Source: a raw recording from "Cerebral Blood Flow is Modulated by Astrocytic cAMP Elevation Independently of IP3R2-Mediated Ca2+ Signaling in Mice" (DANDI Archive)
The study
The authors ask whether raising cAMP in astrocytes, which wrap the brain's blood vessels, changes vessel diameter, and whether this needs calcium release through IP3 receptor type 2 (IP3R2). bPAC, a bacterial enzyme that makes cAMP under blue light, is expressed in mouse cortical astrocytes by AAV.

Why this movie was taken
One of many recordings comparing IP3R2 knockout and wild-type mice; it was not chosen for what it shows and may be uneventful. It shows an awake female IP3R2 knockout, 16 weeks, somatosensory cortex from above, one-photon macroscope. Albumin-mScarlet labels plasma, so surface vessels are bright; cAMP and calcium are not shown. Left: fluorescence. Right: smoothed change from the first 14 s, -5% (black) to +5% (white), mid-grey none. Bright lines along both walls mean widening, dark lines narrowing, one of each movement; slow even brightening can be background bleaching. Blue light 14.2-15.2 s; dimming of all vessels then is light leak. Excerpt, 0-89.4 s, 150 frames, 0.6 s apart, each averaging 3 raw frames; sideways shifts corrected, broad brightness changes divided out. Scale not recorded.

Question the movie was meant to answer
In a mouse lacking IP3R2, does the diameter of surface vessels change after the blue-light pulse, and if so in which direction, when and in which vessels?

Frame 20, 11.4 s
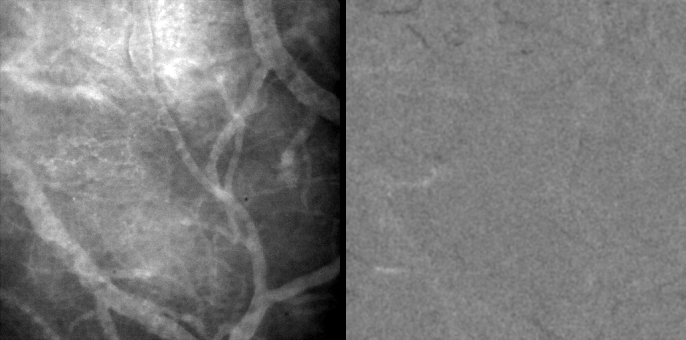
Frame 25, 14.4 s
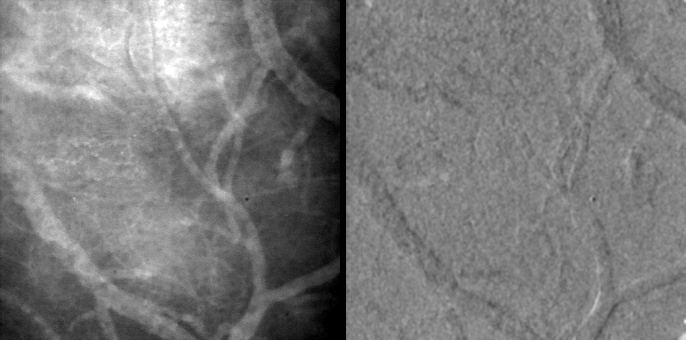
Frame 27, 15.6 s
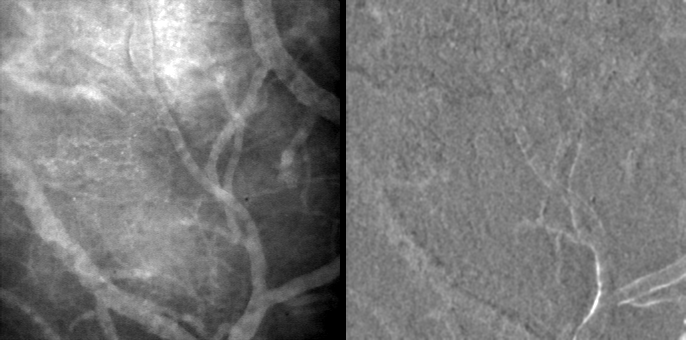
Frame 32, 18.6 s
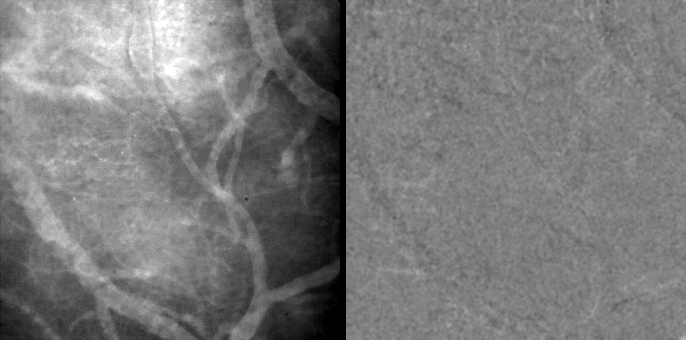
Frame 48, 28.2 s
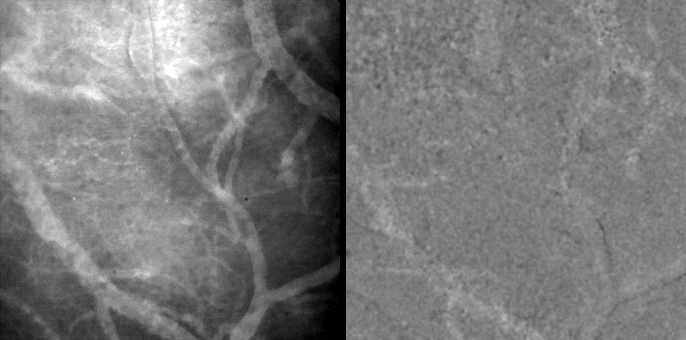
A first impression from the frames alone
Three brief dilations share one spatial pattern, and each follows a brain movement; only one coincides with the light. Seen: this tree widens by about 5-7% at 5.4 s, 11-13% at 15.6 s and about 14% from 81.6 s. The same walls and fine branches light up each time, and the broad trunks do not widen. Tissue shift or relief appears one or two frames earlier (4.2-4.8, 14.4 and 80.4 s). Established: arousal and locomotion dilate pial arterioles within about a second, and blue light can dilate arteries without an opsin. Inference: the animal has a ready-made arousal- or movement-linked dilation that does not need IP3R2, and the light may recruit it by startling the mouse. The light-timed event is then not clearly a cAMP response. The unprompted event being at least as large is the strongest argument in this movie.

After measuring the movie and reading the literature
Arteries widen unprompted as much as after light
In an awake mouse lacking the calcium-release channel IP3R2, the same surface vessel tree briefly widened three times in 90 seconds and only one of the three came with the light flash, so the fast widening after the flash could be a startle response and does not by itself show that the light-driven enzyme acted on the vessels.

The movement part of the first reader's claim does not hold as written: a movement clearly comes first in 1 of 3 events. The dilations themselves are real, 3 of 3. The cause could not be tested, because there is no behaviour trace, sham flash or enzyme-negative mouse.

Width of the lower central vessel and its side branch rose 6.2% at 5.4 s, 12.9% at 15.6 s after the light, and 15.3% at 81.6 s without light; between the second and third events it stayed within 3.7%. The first event is weak (z = 3.7) and rests mainly on its map. With a smooth displacement field fitted out, the maps of the three events match at r = 0.51-0.71, against at most 0.28 in quiet periods. The broad trunks do not widen. The central vessel widens at one wall and shifts a little; the side branch widens at both.

Before the 81 s event a residual motion step precedes widening. At the light both begin in one leak-affected frame, and at 5 s no order can be given. Large steps were followed by a large rise in 2 of 13 cases here, no better than chance, and in 27 of 78 over six recordings (chance 15), mostly from one wild type. Rigid shifts had been removed, so true movement is only partly visible.

All 4 knockout recordings, from 3 mice, dilate after the light, which is unlikely to be coincidence (p about 0.001 with one recording per mouse). Neither wild-type recording does so clearly, but two are too few to compare. In 3 of the 4 knockout recordings an unprompted event is as large or larger (in one, equal within noise). Recording 433 goes against the reading: its light response is the largest event. After the flash, displacement was raised in 4 of 4 knockouts and 0 of 2 wild types, which suits a startle, though dilation itself may move tissue.

The best reading is an ordinary arousal- or startle-linked dilation that does not need IP3R2 and that the flash can recruit. Nearest is PMC10487464: by a closely similar method, opsin-free awake mice dilated 17.9% to a blue LED, and startle was suggested. Locomotion and direct light effects are also known. A cAMP contribution remains possible: an equal unprompted event shows an alternative exists, not that cAMP is inactive. The source paper was not readable; its title and the record's startle and control comparisons suggest the confound was known. What is left as new is small: matching maps for evoked and unprompted dilations in knockouts.

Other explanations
1) cAMP-driven fast dilation as the main cause of the 15.6 s event, about 15-20% (an added contribution is not excluded). For: follows light in 4 of 4 KO recordings; 433 exceeds all its unprompted events. Against: same map as, and no larger than, the 81 s event; cannot explain 2 of 3 events.
2) Direct blue-light relaxation of vessel muscle, about 10%. For: seen in naive mice. Against: PMC10487464 argues a wide LED field has lower per-volume intensity but does not exclude it; cannot explain 2 of 3 events.
3) Movement or focus artefact, about 5%. For: displacement peaks with dilation; central vessel mostly one-walled. Against: opposed walls in the side branch, maps survive fitting out displacement, displacement at most 0.4 px against about 2 px wall motion, trunks do not widen. Focus change is not directly measured.
4) Chance timing at the light: possible in this movie (p = 0.064), unlikely over KO recordings.
5) Displacement caused by dilation rather than preceding it: compatible with 2 of 3 events and zero-lag correlation; only the 79.8 s step argues otherwise.

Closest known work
Nearest: PMC10487464 (opened). Same albumin-mScarlet, thinned-skull, awake macroscope method with blue LED; dilation with and without opsin (14.5% and 17.9%), suggested to be light-evoked startle; spontaneous arteriole dynamics used to identify arterioles. Differs: no IP3R2 knockout, 3 s light; the passages read do not compare maps of spontaneous and light events. Left as new: that comparison, in knockouts.
PMC7556878 (opened in part): locomotion dilates pial arterioles (15.8%) in awake mice; no knockout, no light.
PMC5290324 (opened in part): blue light dilates arterioles in naive mice; fibre light, no spontaneous-event comparison.
PMC3681769 (not opened, abstract): evoked flow increases similar in IP3R2 knockouts; laser Doppler.
PMC6981284 (not opened, abstract): astrocyte Ca2+ and cAMP during air-puff startle; no vessel diameter in the abstract as shown.

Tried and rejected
Noise: maps exceed both spatial-shift (max 0.07) and temporal nulls (max 0.28). Bleaching: half-maximum width and locally subtracted maps keep the events. Could processing produce it? Averaging 3 raw frames (0.6 s) cannot make dilations but hides the order of motion and dilation. The supplied rigid registration removed true whole-frame motion, so the movement test is incomplete. Excerpting 90 s of 320 s could bias how often unprompted events are seen, and other pulses lie outside what can be checked. The right panel's projection is avoided for widths, which come from the left panel; map results in a check use the right panel, a check the left. Light leak affects 14.4-15.0 s, not the 15.6 s peak. Vein in 428 could not be measured. An earlier count of steps (28 of 62) used a looser rule without a shift null and is replaced by a check.

